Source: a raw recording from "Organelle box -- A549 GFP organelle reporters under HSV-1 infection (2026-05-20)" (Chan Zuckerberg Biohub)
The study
Live A549 human lung adenocarcinoma cells, each well carrying one of eight GFP-tagged organelle markers, are left uninfected or infected with mCherry-tagged herpes simplex virus 1 (HSV-1) at MOI 3, then imaged by spinning-disk confocal.

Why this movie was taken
It is one field of the uninfected control (well A4; 9 fields) for the VPS35 marker, to be compared with 16 infected fields in well B4. Nobody chose it for what it shows. Four panels of the same field: top left, GFP-tagged VPS35 (retromer / endosomes), maximum projection that may not span the whole cell depth; top right, label-free phase, one plane; bottom left, viral mCherry, one plane, no virus added here; bottom right, Hoechst (DNA), one plane. There are 8 frames, at 0, 3, 6, 9, 12, 15, 18 and 21 h after virus was added to the infected wells; cells can move, divide or detach unseen between frames. Scale 0.349 µm per pixel. Fluorescence is shown at fixed contrast with gamma 0.7; the brightest parts can saturate. Bleaching, drift and focus are not corrected. Fields of one well may overlap and are not independent replicates.

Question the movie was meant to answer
Without virus, do the VPS35 signal, the cells and their nuclei change over 21 h, and if so how?

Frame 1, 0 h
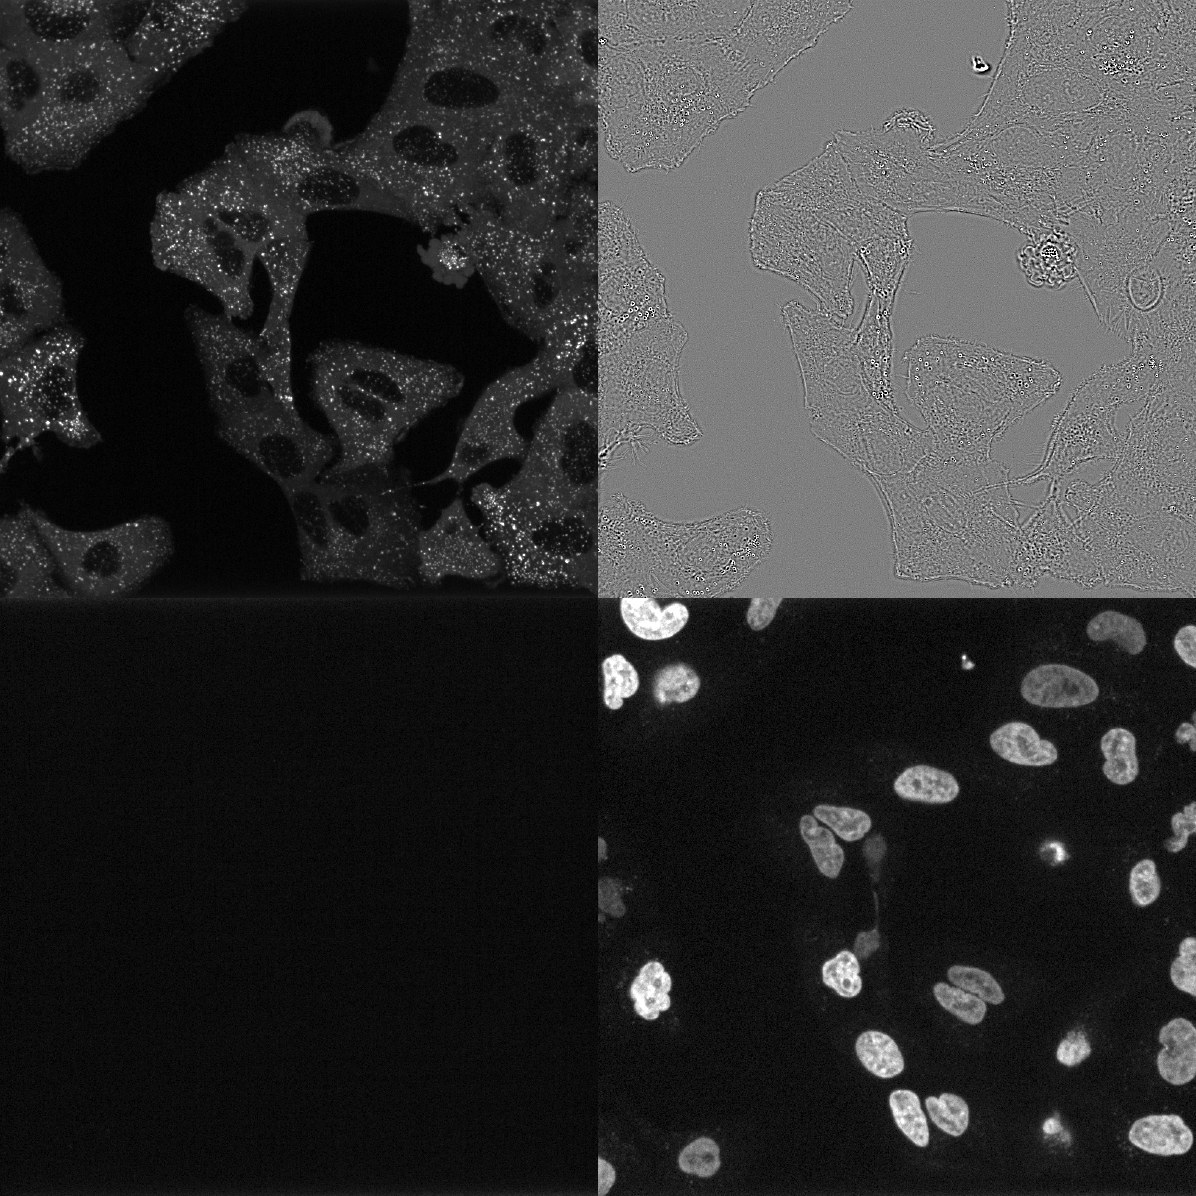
These A549 lung adenocarcinoma cells are sorting membrane cargo through their endosomes. VPS35 is the core scaffold of retromer: from other work, it cycles between the cytosol and endosomes, where the complex gathers receptors into tubules and carriers bound for the Golgi or plasma membrane, sparing them from lysosomes. Both pools appear here, as puncta scattered through the cytoplasm over a diffuse haze that is largely excluded from nuclei. Some cells carry denser, brighter puncta, which could reflect differences in tagged-protein level, endosome load or cell thickness.

With no virus added, the mCherry channel is empty as expected, so this field will show how much endosomes, cells and nuclei drift on their own over 21 h.

The cells are spread in subconfluent islands, with free margins facing gaps they could migrate or proliferate into. Most nuclei are interphase, with textured chromatin and dark areas that are probably nucleoli; several are lobed, and some cells seem to hold two closely apposed nuclei, suggesting earlier failed cytokinesis or sisters not yet apart. In one narrow cell region, two faint DNA bodies are joined by a thin thread, perhaps a chromatin bridge or a stretched nucleus. A rounded, blebbed cell at an island's edge has compact DNA beneath a bright cluster of VPS35 and could be dying or only stressed; two poorly spread lower-right cells also have compact, blurred DNA, so compaction alone is not proof of death. A small free DNA fragment in the gap is better evidence that some cell died earlier.

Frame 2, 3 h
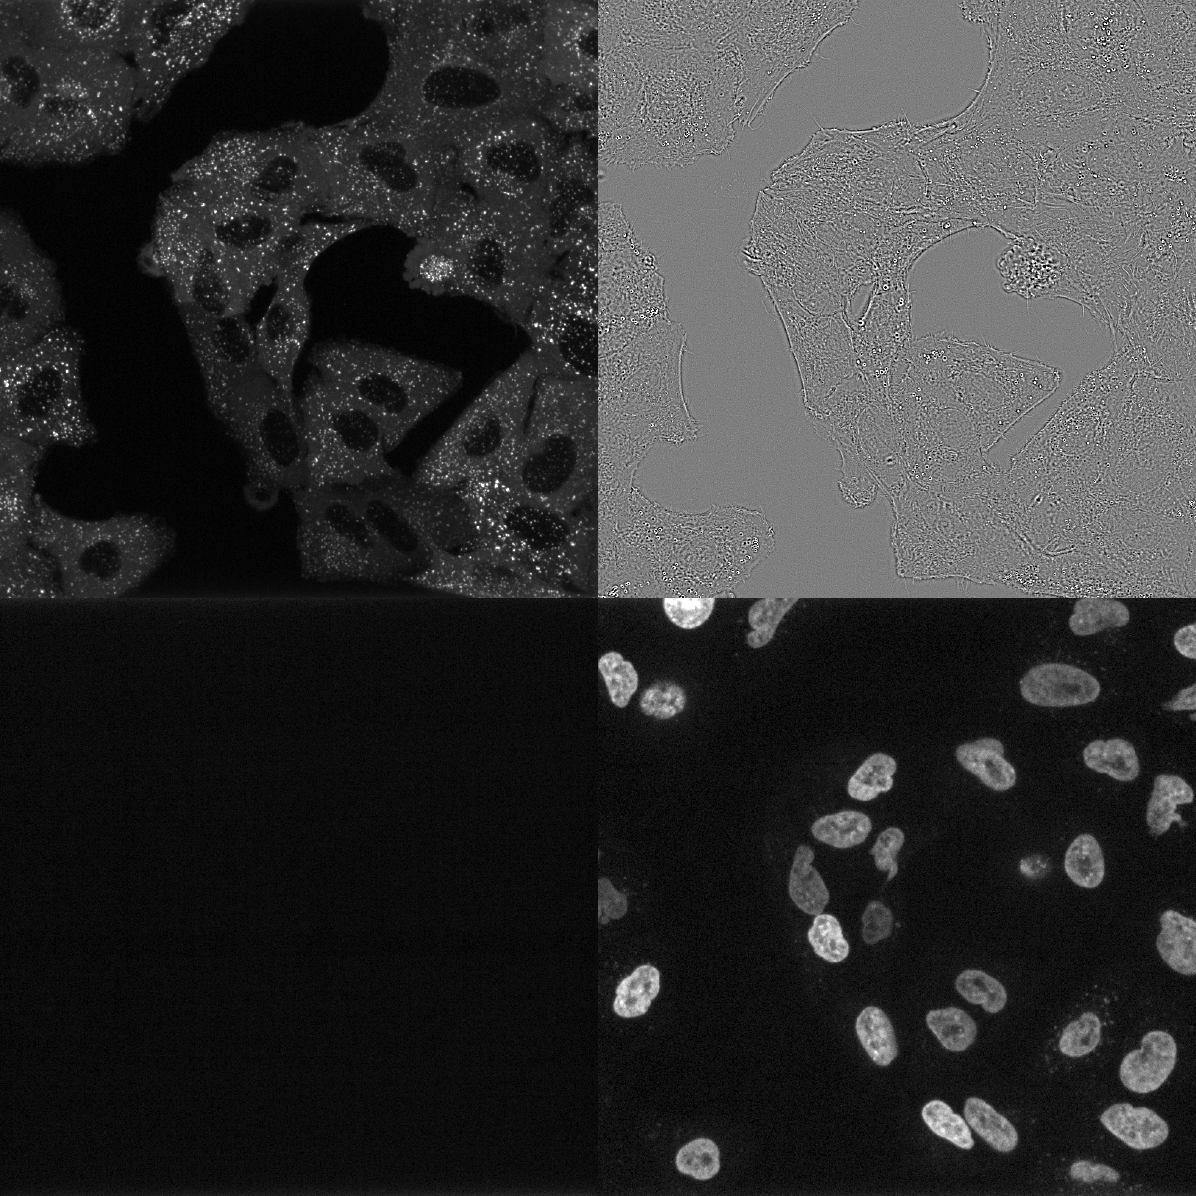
The uninfected cells are spreading and migrating into free space while their VPS35 organisation stays much the same: puncta over a cytosolic haze, with denser and sparser cells side by side. Island margins have advanced, shrinking the central gap from about 4,000 to 2,600 µm². Near its lower side, a spindly cell has become broad and its compact, blurred nucleus now looks flatter and better defined, as expected if spreading flattens the nucleus; Hoechst puncta surround it.

In the upper-left island, one nucleus now has coarsely clumped chromatin, and VPS35 haze overlies most of it (about 0.9 of the surrounding level, from 0.4). It may be entering mitosis with a leaky envelope, or rounding beneath cytoplasm.

The two thread-linked DNA bodies now look like nuclei, the upper with a tail from which a very faint strand still runs toward the lower. This favours a chromatin bridge between incompletely separated sisters over one stretched nucleus.

The closely apposed nuclei on the left have moved apart, and the central pair has gone from about 8 to 17 µm, so they need not have been binucleate cells. The rounded cell remains attached and vesiculated, its DNA dimmer and patchier, which could be damage or its nucleus leaving the single plane. The mCherry channel stays empty.

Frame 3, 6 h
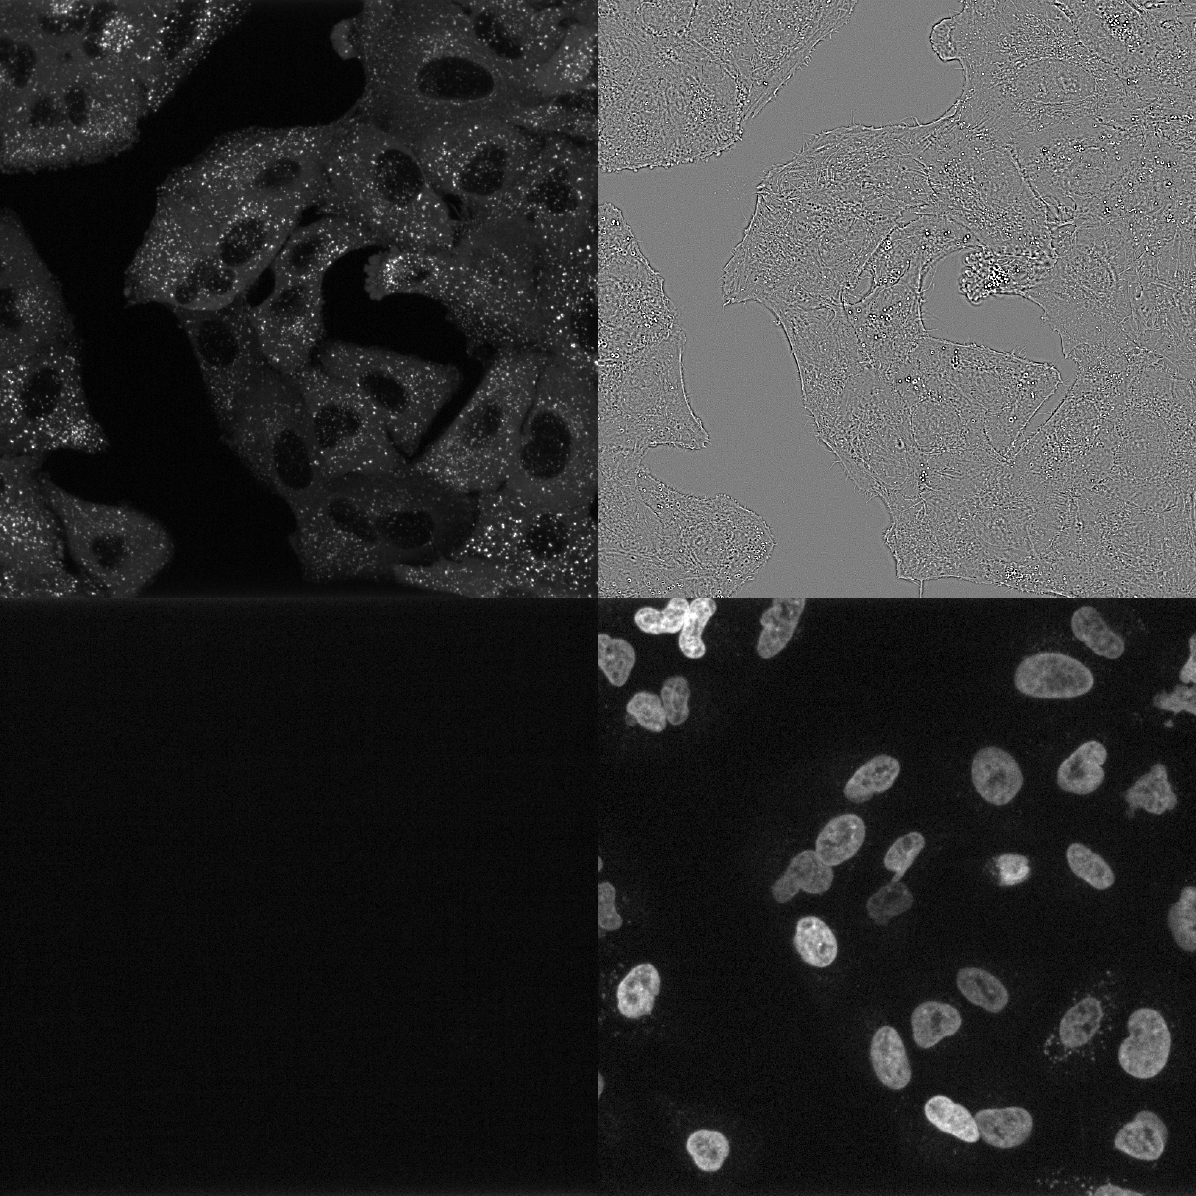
The uninfected island keeps filling its gaps, the central one now about 1,400 µm², and cell number is probably rising. In the upper-left island, the nucleus with clumped chromatin and weakened VPS35 exclusion at 3 h has been replaced by two smaller neighbouring nuclei, each again excluding VPS35, so this cell probably divided. The bright round nucleus at the edge has given way to two elongated, bright bodies; that too fits division, though migration into view or lobing could also explain it.

The vacuolated cell has extended a broad, VPS35-rich margin, and its DNA is now larger and brighter. That argues against continuing death; it is probably a stressed, heavily vacuolated cell re-spreading, its nucleus now nearer the focal plane.

The tailed nucleus now meets its fainter partner, and the strand between them has persisted from 0 h, supporting a chromatin bridge. The lower-right cell that flattened by 3 h still has Hoechst puncta around its nucleus, perhaps dye in lysosomes or cytoplasmic DNA. VPS35 remains punctate over haze, so endosome organisation has held through this migration.

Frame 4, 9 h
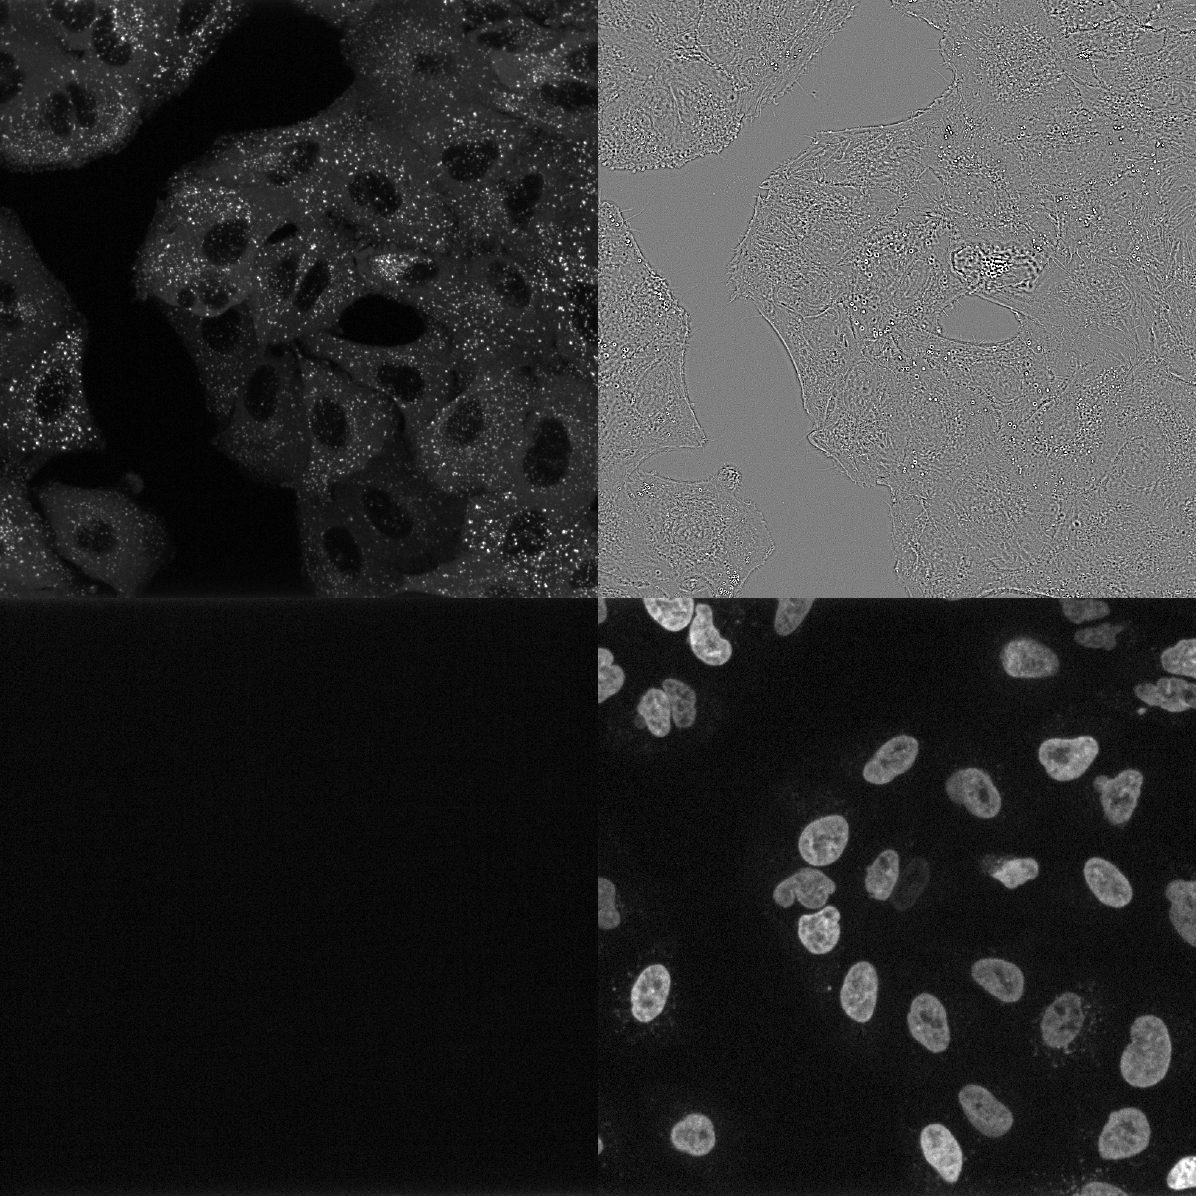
The uninfected sheet is sealing its internal gap: cells have advanced from several sides, closing the slit below and leaving a smooth-edged oval hole of about 400 µm². In other epithelia, crawling lamellipodia and contractile actin cables close such holes together, cables tending to give smooth edges (PMC4510701); the smooth edge suggests tension but cannot separate them. The vacuolated cell is now packed among neighbours, still attached and VPS35-rich beside its elongated nucleus, so it continues to survive.

The two bright nuclei in the upper-left island are broader and less intense, as expected if newly divided daughters are decondensing chromatin, which strengthens the case for division. Near the upper margin, a large oval nucleus has shrunk from about 390 to 225 µm² in the imaged plane, and VPS35 haze now reaches about 0.7 of the surrounding level over it, from 0.3. The cell is probably rounding or entering mitosis, with the envelope leaking or cytoplasm stacked over the nucleus in the projection.

The thread-linked nuclei now lie side by side with no visible link; it may have broken or left the plane. VPS35 elsewhere remains punctate over haze, showing no field-wide endosome reorganisation.

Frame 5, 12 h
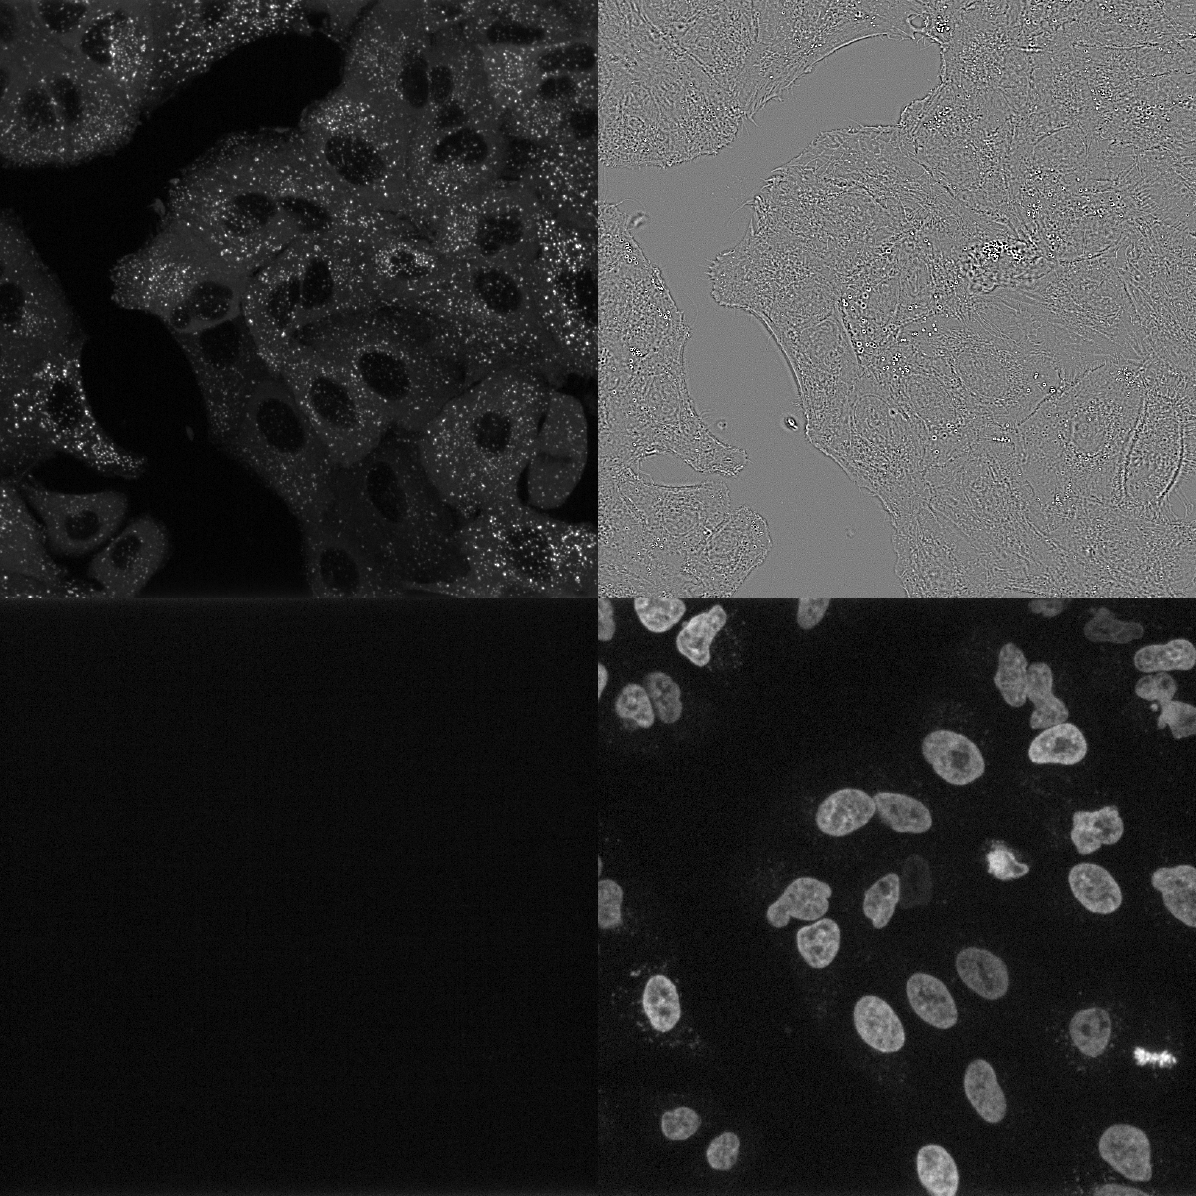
The uninfected cells are still cycling, and one is now caught in mitosis. At the right edge of the sheet, where a large interphase nucleus lay at 9 h, chromosomes form a dense, edge-on metaphase plate. The plate crosses a lens-shaped cell that has drawn away from a neighbour. VPS35 haze now fills the former nuclear area, dimming only along the plate, as expected once nuclear envelope breakdown lets cytosolic protein mix. Puncta persist, at about 7 per 100 µm² against 9 in the cytoplasm of the same area at 9 h, but the very brightest are nearly gone. Endosomal VPS35 has therefore not simply dispersed, though rounding changes how many puncta a projection separates.

The isolated lower-left cell has probably divided: two smaller cells, each with a small nucleus and similarly dim VPS35, replace it. The shrunken upper-margin nucleus has given way to two or more nuclei that again exclude VPS35, so it probably divided too, but neighbours could have moved in.

The sheet has sealed its oval hole, and VPS35-rich protrusions extend from both sides into the remaining gap. The vacuolated cell's nucleus is smaller, brighter and angular, so its survival is again uncertain. Elsewhere, VPS35 stays punctate.

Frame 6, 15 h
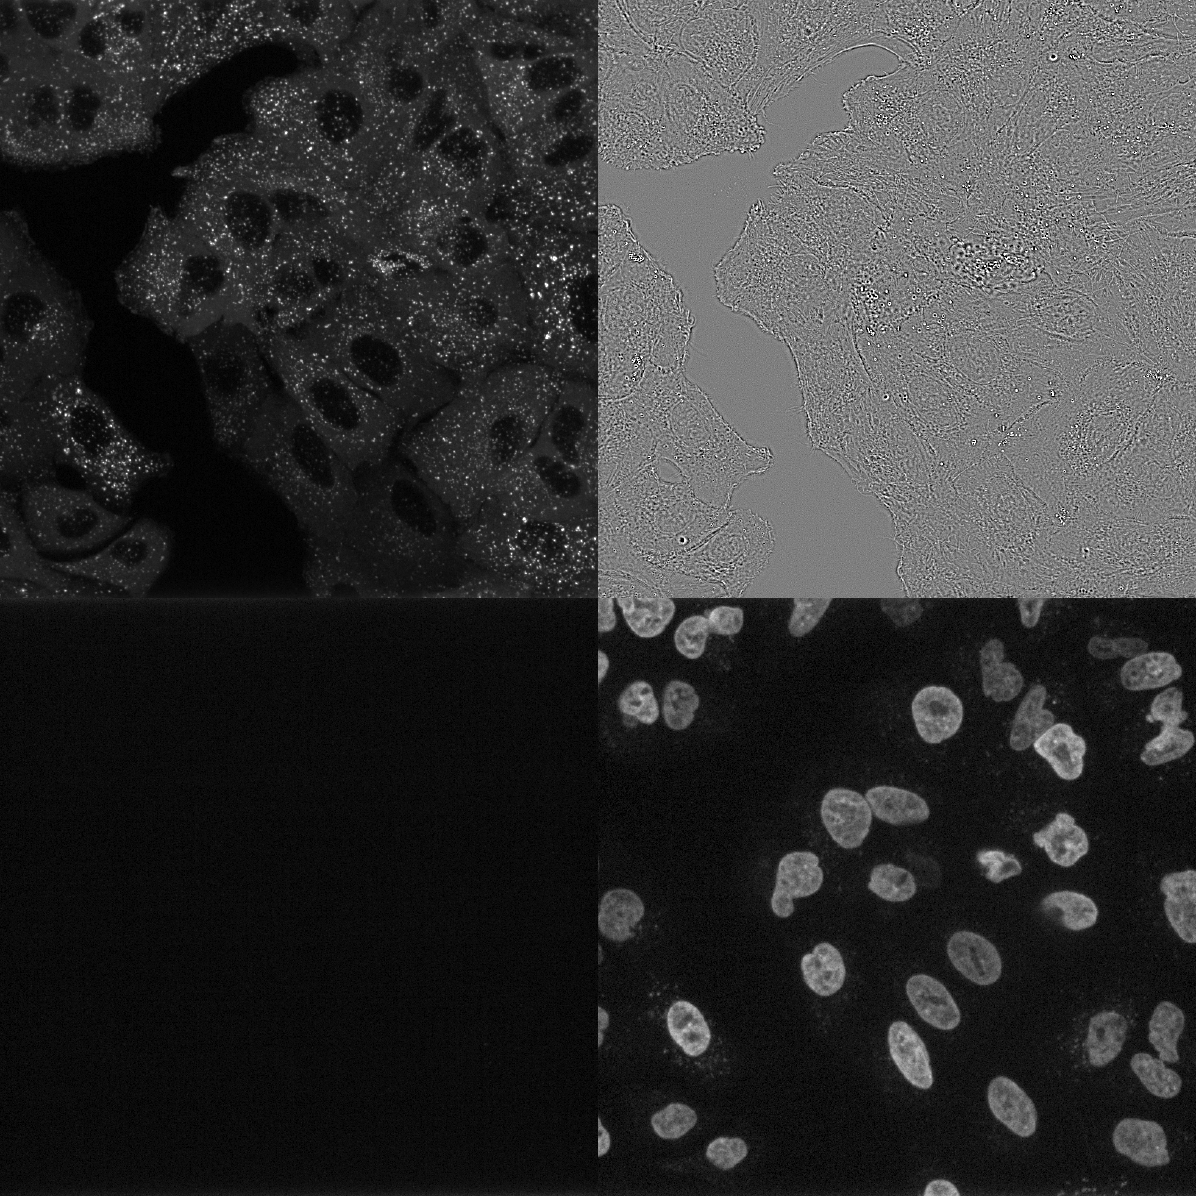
The metaphase cell has completed mitosis within 3 h: two smaller interphase-like nuclei lie where its plate was, their chromatin already decondensed. VPS35 is again excluded from both nuclei, which fits rebuilt envelopes keeping this cytosolic protein out. The daughters' cytoplasm holds puncta at about the density seen at metaphase, 7 per 100 µm², with a few very bright ones again. Endosomal VPS35 has therefore passed through this division without a clear loss and recovery, although flattening could make puncta easier to see.

In the upper-left island, two small, touching nuclei replace one irregular nucleus, suggesting another division, although lobing or migration remains possible. Division and spreading together are probably filling the space: the central sheet and upper-left island have pushed lamellae toward each other, leaving a narrow channel, and the lower-left cells have reduced the gap between them to a small hole.

The vacuolated cell persists, but its nucleus is dimmer and crumpled, with VPS35 gathered brightly beside it. This looks like continued stress, without clear nuclear fragmentation. Elsewhere VPS35 remains punctate, and mCherry remains empty.

